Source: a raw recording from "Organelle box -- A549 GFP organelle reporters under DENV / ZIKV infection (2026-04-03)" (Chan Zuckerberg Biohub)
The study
Live A549 human lung adenocarcinoma cells, each well carrying one GFP-tagged organelle marker, were imaged in 3D every 6 h on a spinning-disk confocal, in two uninfected wells, one Dengue-virus well and one Zika-virus well per marker. Filming began a few hours after virus was added to the infected wells; the dose is not given.

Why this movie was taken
It is one uninfected control field (well A4) of many fields with this marker, filmed for comparison with the infected wells; it was not chosen for any event. Left panel: GFP-tagged RPL36, a ribosome marker, as a maximum projection that may not span the full cell depth, reduced in size and shown with gamma 0.7; the brightest parts can saturate. Right panel: label-free phase of the same field, one plane, reconstructed from brightfield. Scale 0.352 µm per pixel, so each panel is about 210 µm wide. There are only 4 frames, at 0, 6, 12 and 18 h after the first; cells can move, divide or detach unseen between them. Contrast is fixed; bleaching, drift and focus are not corrected.

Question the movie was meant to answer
Without virus, do the RPL36 signal, cell shape and cell number change over 18 h, and if so how?

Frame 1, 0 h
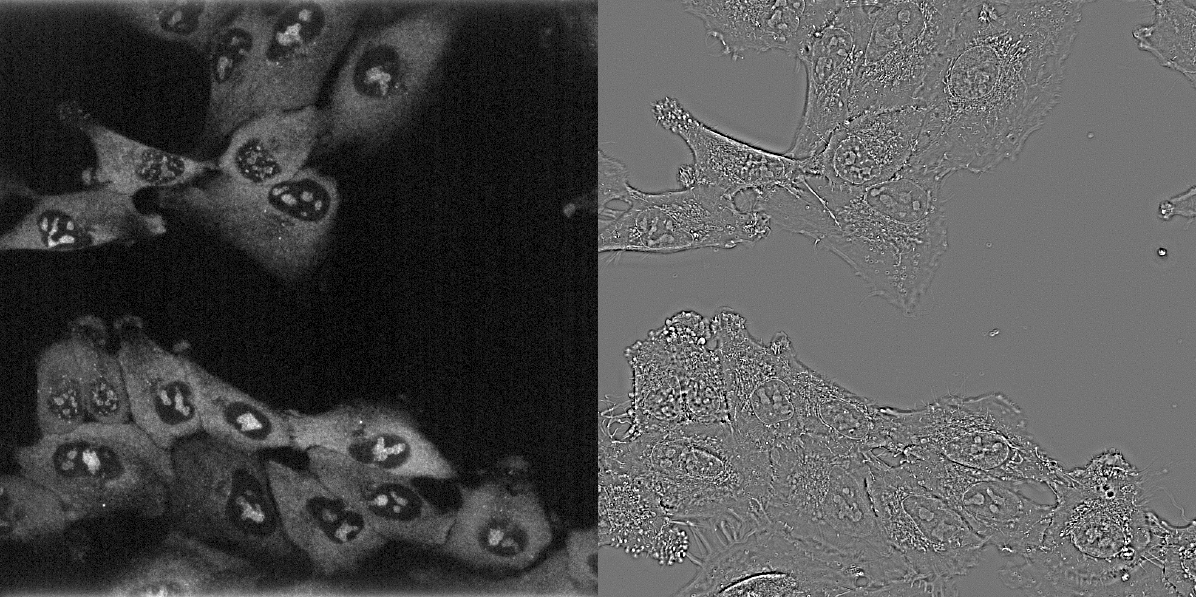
These A549 lung epithelial cells carry GFP on RPL36, a protein of the large ribosomal subunit, so the signal traces ribosome production and use. Ribosomal proteins are generally made in the cytoplasm, imported into the nucleus and assembled with rRNA in nucleoli, then exported in subunits for translation. The cells show both ends of that route: RPL36 fills the cytoplasm diffusely and concentrates in nucleoli, while the nucleoplasm between stays dark, as expected if little of it lingers in transit. This uninfected field sets the baseline for what growth, division and movement alone do to the marker.

Roughly twenty cells form two loose islands separated by bare substrate. They are spread and flat, with thin lamellae and ruffled or knobbly protrusions at free edges, and none is clearly rounded for mitosis. Most nuclei hold one to a few large, irregular nucleoli, but four contain many small RPL36 bodies. These lie as two neighbouring pairs, one side by side in the lower island, the other joined by a narrow strand in the upper. They are probably sisters in early G1, when nucleoli re-form as small bodies and then fuse; nucleolar stress is less likely given the pairing and normal neighbours. Fusion by 6 h would support this.

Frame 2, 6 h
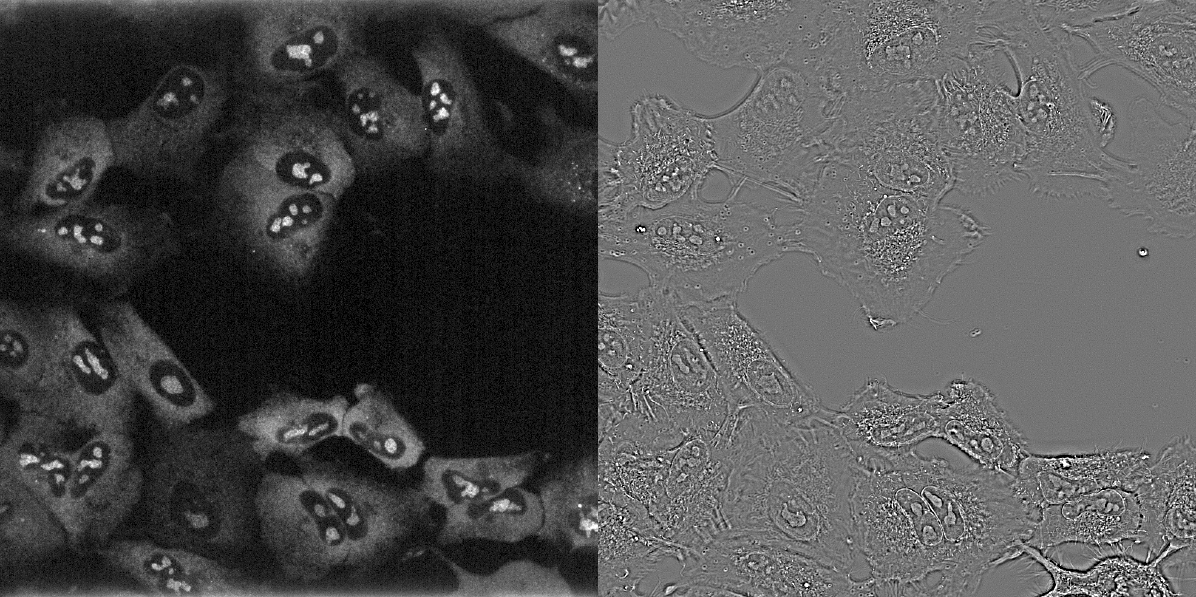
The cells appear to have carried early-G1 nucleolar assembly to completion: none of the visible nuclei is still filled with small RPL36 bodies, and nearly all hold a few large nucleoli. This supports the earlier reading of newly divided sisters. In the upper island, their likely successors have irregular, merged or fewer nucleoli, but the 6 h gap and migration leave their identities uncertain. In the lower island, the speckled pair has no clear match and may have partly left the field.

Cells also spread and migrated into open substrate, so the two islands now meet along one side, and others have entered the field's edge. Slightly more nuclei are visible. Two small, bright-cytoplasm neighbours on the lower island's free edge may be daughters of the single bright cell there before, but no mitosis was caught, and immigration could also raise the count. RPL36 keeps its nucleolar–cytoplasmic distribution, suggesting that ribosome production continues through growth and movement.

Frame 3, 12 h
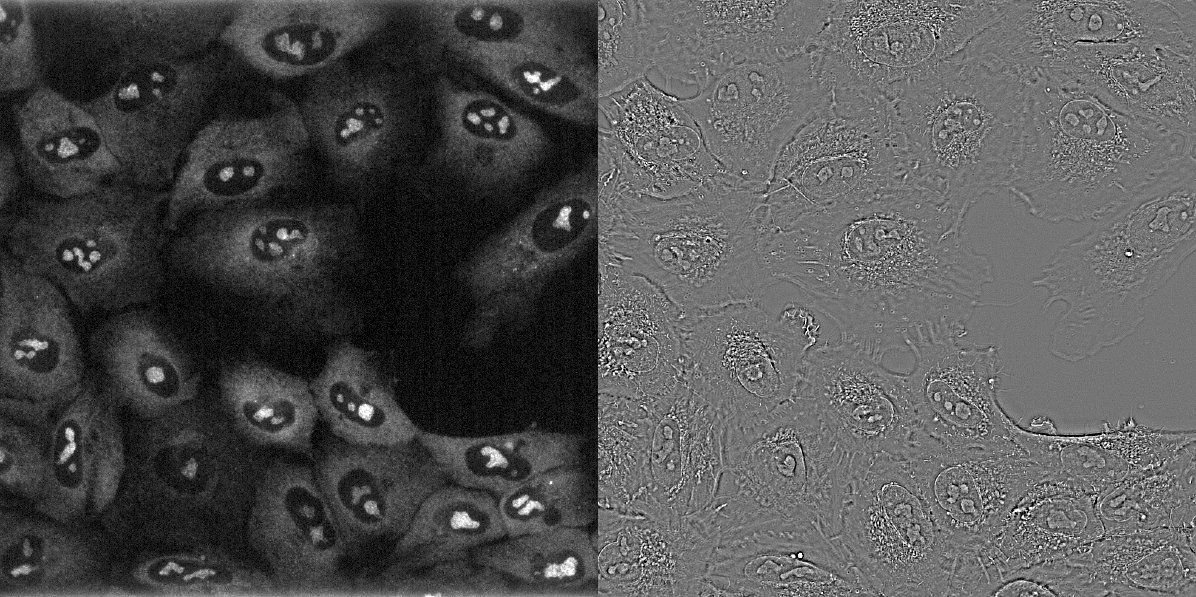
The epithelial cells are closing the gap by spreading and crawling: the islands have now joined along a broad front, leaving one large bare patch. The upper-island cell bordering it extends a wide, thin lamella, another cell has entered from the side, and the lower border is a smooth concave edge, probably under actomyosin tension. Two nuclei pressed together in the upper island at 6 h probably now lie in separate cells, as do a close pair in the lower island, arguing against binucleate cells.

The two small, bright-cytoplasm neighbours are now larger, flatter and dimmer, consistent with daughters spreading after division; thinning probably contributes to the dimming, though bleaching cannot be excluded. Visible nuclei rise from about 23 to 27, partly through immigration; no mitosis was caught. RPL36 remains nucleolar and cytoplasmic. One thin lower-island cell still has dim cytoplasm, and its nucleolus stays at about half the typical brightness, as at 6 h. What is probably the same cell had an ordinarily bright nucleolus at 0 h, so this is not simply a fixed low expression level; its spreading, focus or a real fall in nucleolar RPL36 could explain it.

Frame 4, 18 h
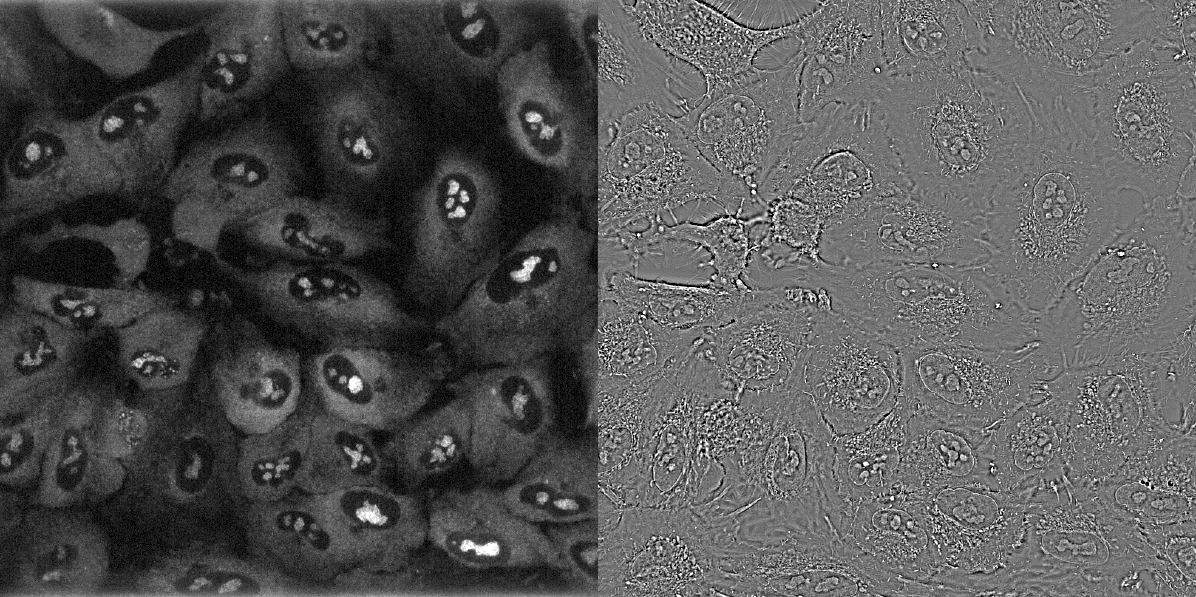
The epithelial cells have closed the right-hand bare patch by migrating in from several sides. The upper cell with a cluster of large nucleoli and the elongated right-hand cell both advanced, recognisable by their nucleolar patterns, and the concave lower border is gone. Elsewhere the sheet has opened: on the left, where thin lamellae met at 12 h, and at the top, cells pulled back into thick concave edges, leaving bare gaps crossed by fine retraction fibres and knobby, weakly labelled remnants. Local contractility probably exceeded adhesion there. Loss of a cell is possible, but no death was caught.

Nucleolar rebuilding has probably begun again. Where a cell with one large nucleolus lay at 12 h, two neighbours joined by a thin strand now contain many small RPL36 bodies, one throughout its visible nuclear area and the other alongside larger nucleoli. They are probably early-G1 sisters, though the second nucleus is more advanced and no mitosis was caught. Beneath the former wide lamella, two elongated nuclei replace one; division or immigration could explain this. Visible nuclei rise from about 27 to 33, with immigration still contributing.

RPL36 remains nucleolar and cytoplasmic, without obvious population-wide dimming. Without virus, crowding and shape change substantially, while ribosomal organisation changes mainly in probable newly divided cells.

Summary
Ribosomal proteins are known to be made in the cytoplasm, imported into the nucleus, assembled with rRNA in nucleoli and exported in subunits (shown with another large-subunit protein, RPL27-GFP, in HeLa cells; PMC1885954). These uninfected A549 cells fit that route throughout: RPL36 is bright in nucleoli, diffuse in the cytoplasm and sparse in the nucleoplasm. At 0 h the cells form two loose islands, and two neighbouring pairs of nuclei contain many small RPL36 bodies, probably sister cells rebuilding nucleoli in early G1. By 6 h most visible nuclei hold one to several larger nucleoli, consistent with fusion, although the pairs cannot be tracked with certainty. By 18 h another probable sister pair with small bodies, joined by a thin strand, lies where a cell with one large nucleolus was at 12 h. The cells spread and crawl into bare substrate, so the islands touch by 6 h and join broadly by 12 h, when one large bare patch remains. By 18 h migrating cells have closed it, while cells on the left and at the top have pulled apart. Visible nuclei rise from roughly 21 to 33, through immigration and probably division, though no mitosis was caught.

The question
Partly answered. Comparing 0 h with 18 h, cell number in the field rises by rather more than half, but the frames cannot apportion this between division, immigration and loss. Shape changes clearly: cells flatten and extend lamellae at 6 and 12 h, bare substrate falls from about 33% of the field at 0 h to 18% at 6 h and 6% at 12 h, and at 18 h the sheet is more crowded, with local retraction. RPL36 stays nucleolar and cytoplasmic in every frame, and mean field signal rises by roughly a quarter as cells cover more area, with no population-wide loss. Some cells have dimmer cytoplasm as they spread, but thinning, focus and bleaching could contribute, so total RPL36 per cell cannot be judged. Steady RPL36 signal also does not measure the rate of ribosome production. Three other uninfected fields, one from this well and two from another, also filled most of their bare area while keeping the RPL36 pattern, so the trend is not peculiar to this field; two wells still give little estimate of variation.

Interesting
First, the neighbouring nuclei with many small RPL36 bodies at 0 h and again at 18 h suggest that nucleolar number could report time since division. In another uninfected field, two neighbouring cells with large nucleoli at 6 h are followed at 12 h by a cluster of four speckled nuclei, and at 18 h by four nuclei with fewer, larger nucleoli. I am fairly confident; nucleolar stress is less likely. Filming every 10 min with a cell-cycle reporter would test this, and would help avoid mistaking G1 cells for a viral effect.

Second, a lower-island cell has weak cytoplasmic RPL36 in all four frames, yet its nucleolus is ordinarily bright at 0 h and only about half as bright as is typical from 6 h on. Its identity is likely but not certain. Low expression alone does not explain the drop; spreading, focus or reduced nucleolar RPL36 could. Frequent full-depth imaging with a whole-cell volume marker and staining for total RPL36 would separate these.

Third, at 18 h cells on the left retract into thick, curved edges with fine retraction fibres while the opposite gap closes. Similar contracted cells with concave edges appear in other uninfected fields, so such shapes need not be viral. Local contractility may have exceeded adhesion, or a cell may have died or detached; I am unsure which. Faster imaging with myosin, E-cadherin and caspase reporters, with and without a ROCK inhibitor, would distinguish them.

